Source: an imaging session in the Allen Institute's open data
# Somatostatin cells that take turns: with the picture, after the picture, and during the film

Somatostatin (Sst) interneurons are often drawn as a single box in diagrams of visual cortex. They pool the firing of nearby excitatory cells and return inhibition in proportion, so a strong image should turn them all on and a blank screen should turn them all off.

The 39 Sst cells recorded in this mouse did not fit in one box. Six worked in reverse. They fell quiet when a picture appeared and became active after it vanished, and for five of them the amount of activity depended strongly on which picture it had been. Seven others responded to essentially one picture out of eight. When a film replaced the flashed pictures, some of the most strongly driven cells went silent, while three that had ignored the pictures for an hour each began to fire at one precise moment of the film. The source of Sst inhibition changed with the content and timing of what was on the screen.

## The circuit and the experiment

Other work shows that Sst cells in the upper cortical layers mainly inhibit the dendrites of pyramidal neurons. Their excitatory inputs strengthen during repeated firing, which makes their inhibition arrive late (PMC10601374). They inhibit, and are inhibited by, interneurons containing vasoactive intestinal peptide (VIP). Sst cells usually prefer high contrast and VIP cells low contrast (Millman and colleagues, 2020, PMC7591255).

Here a six-month-old male mouse, head-fixed but free to run, expressed the calcium indicator GCaMP6f in its Sst cells. A two-photon microscope followed 34 cells in primary visual cortex (V1), at four depths from 73 to 298 µm, and five in the neighbouring lateromedial area (LM), about 11 times a second. Fluorescence is an indirect measure of firing and outlasts it by several tenths of a second.

For an hour, natural pictures appeared for 250 ms each, separated by 500 ms of grey. One picture repeated until it changed to another, and licking after a change earned water. There were 283 changes, and 184 flashes were unexpectedly omitted. The eight pictures were not those used in training, but this was the mouse's fourth session with them. Five minutes of grey came before and after the task, followed by ten repeats of a 30-second film.

The mouse ran for 80% of the task and performed poorly. It caught 22% of the scored changes in the first half hour and 4% in the second. These are therefore the cells of an active animal that was mostly not reporting what it saw.

## Six cells are active between the pictures

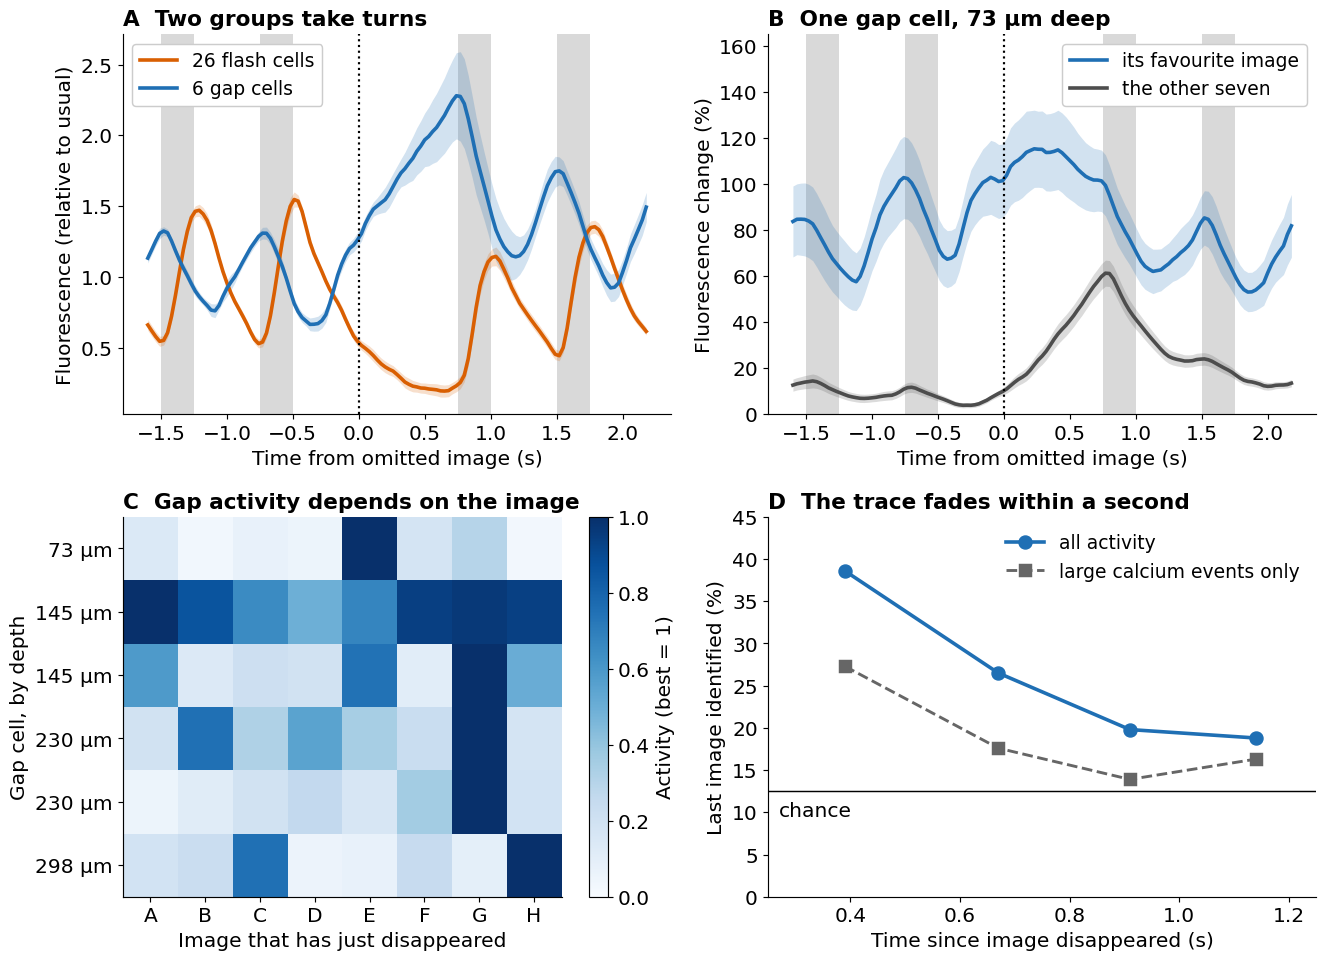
Twenty-six cells, including all five in LM, were more active during the pictures than between them. These "flash cells" reached half their peak a median of 145 ms after picture onset. When a picture was omitted, their fluorescence simply kept falling (panel A, where grey bars mark pictures).

Six "gap cells" did the opposite. Their fluorescence began to rise 60–190 ms after the picture disappeared, reached half its peak at about 250–380 ms, and climbed until the next picture cut it off. Calcium events during the picture fell to 1–21% of their level in the gap. Gap cells made up 18% of the V1 sample and occurred at all four depths. The reversed rhythm held in both halves of the hour, during running and standing, and without licking. The remaining seven cells responded weakly or followed neither pattern.

An omission stretches the grey from 0.5 to 1.25 seconds. In four gap cells the signal grew another 1.5 to 2.9 times in the extra time, and in two it stayed roughly level. This need not mean surprise. The rise began before the missing picture was due, and all six were on average at least as active on the long grey screens, when nothing was expected, as they were in the task. Flash cells dropped to a median of 29% of their task activity on those screens.

Ramping between familiar pictures and through omissions is a known habit of VIP cells in this task (Garrett and colleagues, 2020, PMC7043888). It is unexpected in Sst cells, which are almost always excited by gratings if they respond at all (Bugeon and colleagues, 2022, PMC9279161). The simplest explanation is that gap cells have a standing drive which each picture interrupts, through inhibition or loss of excitation. They may be related to the spontaneously active Sst cells that Knoblich and colleagues found to be uncorrelated with their neighbours (2019, PMC6557841). The six shared little of their gap-to-gap variation, with pairwise correlations between −0.09 and 0.23, but flash cells were about as independent (median 0.05), so the link is a guess.

One of the seven remaining cells, 73 µm deep, mixed the two patterns. It responded during one picture, rose in the gaps after another, and was active at the end of 17% of omissions. Its omission responses were strongest between minutes 30 and 40 of the task. It was almost silent on the long grey screens, but also in the neighbouring first and last ten minutes of the task, so it offers no clear evidence of surprise either.

## The gap carries a short trace of the last picture

The screen is identical in every gap, yet five of the six gap cells clearly distinguished the gaps by what had come before (panel C). Each was 2.8 to 9.4 times as active after its favourite picture as after a typical one. Their preferences in the two halves of the hour correlated at 0.84–0.99. Release from suppression is not the whole story: after its favourite picture, each was 1.7 to 4 times as active as on the long grey screens at similar running speeds.

The activity of the six cells in a single gap identified the preceding picture 39% of the time on held-out trials. Chance is 12.5%, and shuffled labels never exceeded 16%. Accuracy was unchanged after allowing for running, pupil size, gaze, licking and brain motion. The surrounding mesh of Sst fibres did almost as well (32%), but its differences between pictures were only 3–27% of those in the cell bodies, too small to account for them. Leftover calcium cannot be the whole explanation either. In the first gap after a change, fresh calcium events pointed to the new picture 31% of the time and to the old one 11% of the time.

Omissions reveal how long the trace lasts (panel D). Accuracy fell to 27% about 0.7 seconds after the picture and to 19% at 1.1 seconds. Counting only large calcium events, it was no longer reliably above chance by 0.9 seconds.

The most selective gap cell shows one way the trace can fade (panel B). In an ordinary gap it was nine times as active after its favourite picture as after the others. Given the longer pause, it became active after the others too, and its estimated firing differed by only 1.2-fold at the end. The picture mainly determined how soon this cell came on.

A plausible mechanism is input from excitatory cells that respond to the disappearance of particular features, combined with a suppression that wears off at different rates. Such responses could begin as early as the retina, like an afterimage. Spike recordings in this task likewise suggest that ramps in visual cortex are after-effects of the previous picture (PMC12094227). The trace lasts long enough to bridge the normal gap, so picture-specific inhibition could still be acting when the next picture arrives. That it helps compare one picture with the next is only a guess.

## Some flash cells answer a single picture

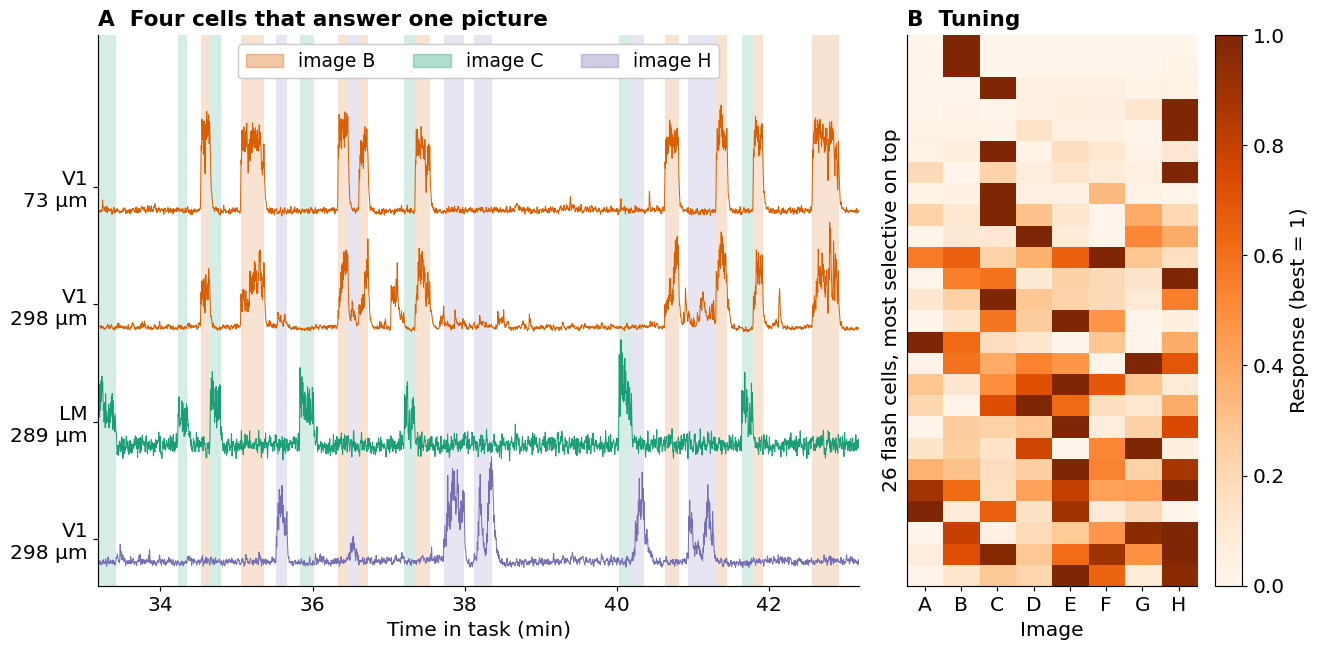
A cell that pooled its neighbours indiscriminately should respond to most natural scenes. The median flash cell gave a response above half its maximum to only two of the eight, and its second-best picture evoked 56% of its best response. In seven of the 26 cells, the second-best picture evoked less than a quarter of the best response, and in three it evoked about 5% or less. These values come from trials other than those used to rank the pictures.

The extreme case was a V1 cell 73 µm deep, shown in the top trace. It responded to 98% of the 638 flashes of one picture and to 0.1% of the flashes of the other seven. A cell at 298 µm preferred the same picture almost as exclusively. The two were not one cell seen twice: they lay in different parts of the field, and their flash-to-flash variations correlated at only 0.15.

Every picture was the favourite of at least one cell. Together the 26 flash cells identified the picture on 96% of held-out single flashes. Sst activity here therefore carried detailed information about the scene.

Such sharpness could come from a selective set of excitatory inputs, or from a high threshold that only the best picture crosses. Calcium imaging exaggerates it, because bursts are visible and isolated spikes often are not. Even so, a cell that bursts for one scene and barely stirs for seven is doing more than reporting overall contrast.

## The film recruits a different cast

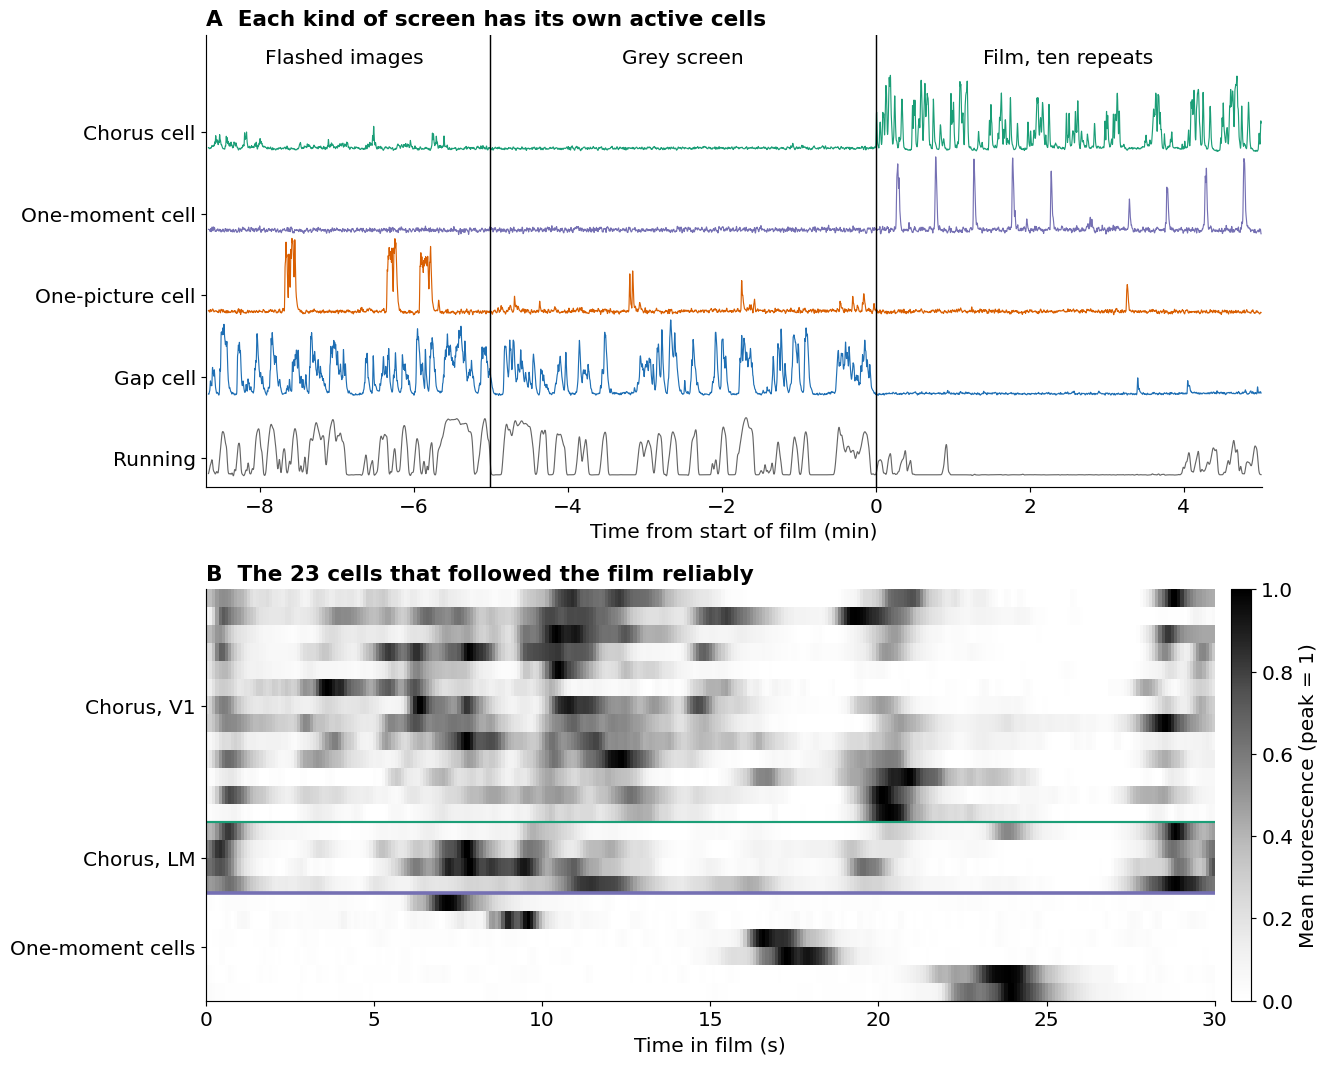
Twenty-three cells followed the film reliably, meaning that their responses correlated above 0.4 between repeats. They did so in two ways.

Seventeen, all flash cells, formed a loose "chorus". They rose at several shared passages and fell quiet together, most clearly around 25 seconds into the film. Their film responses correlated at a median of 0.44 between cells, against about zero when shifted in time, and at 0.36 between V1 and LM. Yet their preferences among the still pictures were unrelated, with a median correlation of 0.02.

The film also drove them to higher peaks. Its best moment evoked a median of 4.0 times the peak produced by their best picture late in the task. Across all 26 flash cells the factor was 3.0. Part of the advantage is that a film offers many more scenes. The best of just eight randomly chosen moments still evoked 1.9 times the estimated firing of the best picture in the chorus, but only matched it across flash cells as a whole. Running does not explain the chorus's activity. In the six repeats when the mouse stood still, these cells were 2.4 times as active as in the last ten minutes of the task, although pictures had filled only a third of that time.

The other six reliable cells fired at just one moment, for 1.2–2.7 seconds, and peaked there on nine or ten of the ten repeats. Three had shown no appreciable response to any picture. From the task alone they would have been called unresponsive.

Other cells dropped out. Four of the eight most selective flash cells gave film responses below 4% of their best picture response. All six gap cells were less active on average than on the preceding grey screen, and two fell to 2% or less. Those two depended on running, which the mouse largely stopped during the film, but they still fell by more than 90% at matched speeds. A continuous film apparently leaves them few gaps. One gap cell, counted among the six one-moment cells, did burst strongly about 24 seconds in, as the chorus went quiet. Three others occasionally burst there too, so this passage may act on them like a gap.

The chorus is the closest thing here to the textbook Sst cell, and probably follows widespread excitation driven by motion or contrast. The one-picture and one-moment cells may be a single kind of narrowly tuned cell, whose trigger happened to occur in one stimulus set or the other. Two cells belonged to both groups.

## Repetition strengthens some cells, and a pause weakens them

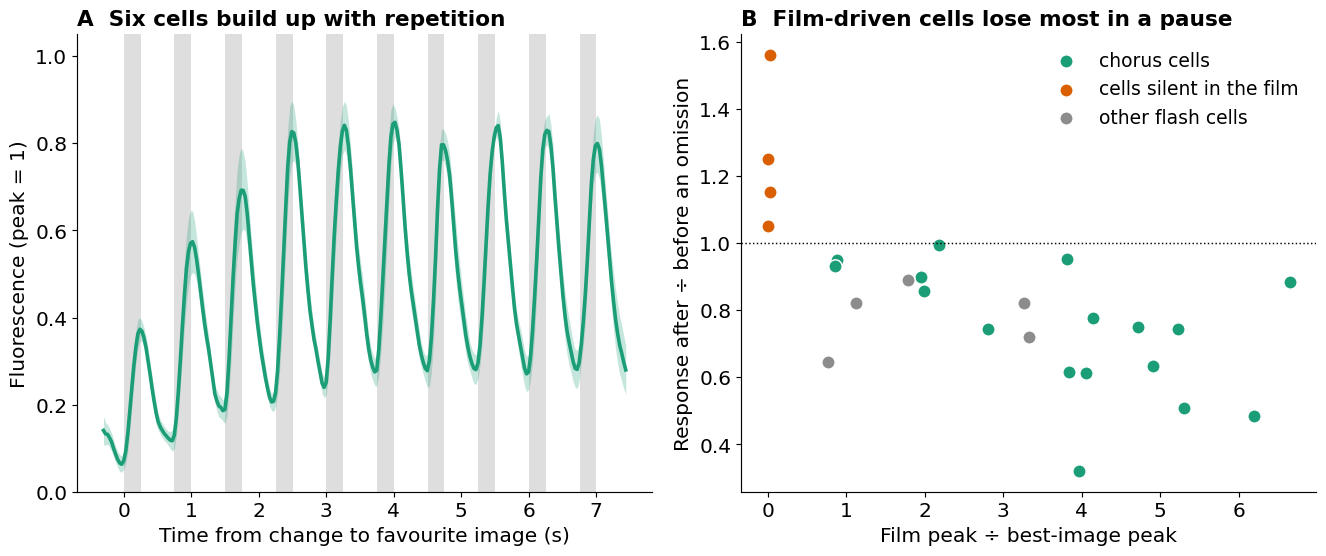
The change of picture, the one event that could earn water, was not special to the flash cells as a group. Their response to a change was a median of 1.09 times that to the preceding repeat, which was not a reliable difference (p = 0.8). Rewarded and unrewarded changes evoked similar responses.

That average hides opposite behaviours. In six cells, the first flash of the favourite picture evoked only 34–60% of the response to the seventh through tenth flashes. On average they reached full strength by the fourth flash, a little over two seconds later (panel A). The growth survived allowance for running, pupil size and licking, and was too large to be simply accumulating calcium, though the indicator may exaggerate it. Five of the six lay at 230 µm, in both V1 and LM. Three other cells adapted instead, with first responses about 20–25% larger than later ones. For the population as a whole, the apparent growth depended on how lingering calcium was treated, so build-up is established only for a subset.

A single omitted flash weakened the next response in the chorus cells by a median of 25%, a loss that is clear only once lingering calcium is allowed for. The four cells that ignored the film were spared. They responded 5–56% more strongly after the pause, though only two of them clearly so. Across the 26 flash cells, the more a cell favoured the film over the pictures, the more it lost after an omission (panel B; rank correlation −0.70, p < 0.001). The relation held within imaging planes, and weakened to about −0.5 without the four film-silent cells. It was found by exploration and needs repeating in other mice.

Two measurements made with different stimuli thus suggest one property: some Sst cells need sustained input. Their facilitating synapses would favour a continuous film over brief flashes. But facilitation at single synapses is generally short-lived, and a build-up over two seconds may need a slower partner. One guess is the VIP cells, whose activity during an omission could suppress the next Sst response. They were not recorded here. Either way, these cells would supply the least inhibition just after a picture is new or has been briefly absent.

## Running changes the gain, while preferences last the hour

All 26 flash cells responded less when the mouse was standing than when it ran faster than 25 cm/s, and 22 did so significantly. For the same pictures at the same stage of the session, standing responses were a median of 66% of running responses. The effect remained without licking. Speed and pupil size each contributed, and brain motion did not explain it. On a grey screen, where the typical flash cell was nearly silent, running made essentially no difference.

This matches earlier findings that locomotion boosts Sst cells during visual stimulation but much less in darkness (Pakan and colleagues, 2016, PMC5030095). It probably reflects stronger visual drive from the excitatory cells that feed them. The gap cells were divided. Two dropped to 17% and 24% of their running activity when the mouse stood, while the other four were unchanged or up to 1.6 times as active. Gap cells are therefore unlikely to be one uniform type.

Over the hour, as the mouse all but gave up the task, flash cells kept their picture preferences, with a median correlation of 0.96 between early and late. They showed no general fatigue, and late responses were a median of 1.19 times early ones. Individual flash and gap cells did change greatly, from about a quarter to more than three times their starting amplitude. However, those changes tracked each cell's resting brightness (rank correlation 0.54). Slow drift of the focal plane could produce both, so they are not evidence of learning.

## What this one session supports

In this mouse, different Sst cells were active during a picture, just after it, and during continuous vision, and both the flash cells and the gap cells were selective for what had been shown. If they inhibit their usual targets, a blank screen does not release pyramidal dendrites from all Sst inhibition. It hands the job to a smaller set of cells that, for up to about a second, still reflect the last scene.

The fractions rest on 39 cells bright enough to be detected, and the labels describe behaviour rather than molecular types. The mouse line also marks some fast-spiking interneurons, about 6–10% of labelled cells in most cortical areas and layers, and 2–3% in upper V1 (Hu and colleagues, 2013, PMC3857604). That makes mislabelling an unlikely account of all six gap cells, though it could explain an individual oddity. Whether gap cells are a fixed subtype, or ordinary Sst cells whose receptive fields these particular pictures happen to suppress, remains open. Their quietness through most of the film favours a lasting difference, while the cell that was active during one picture and after another shows that the two patterns can coexist.

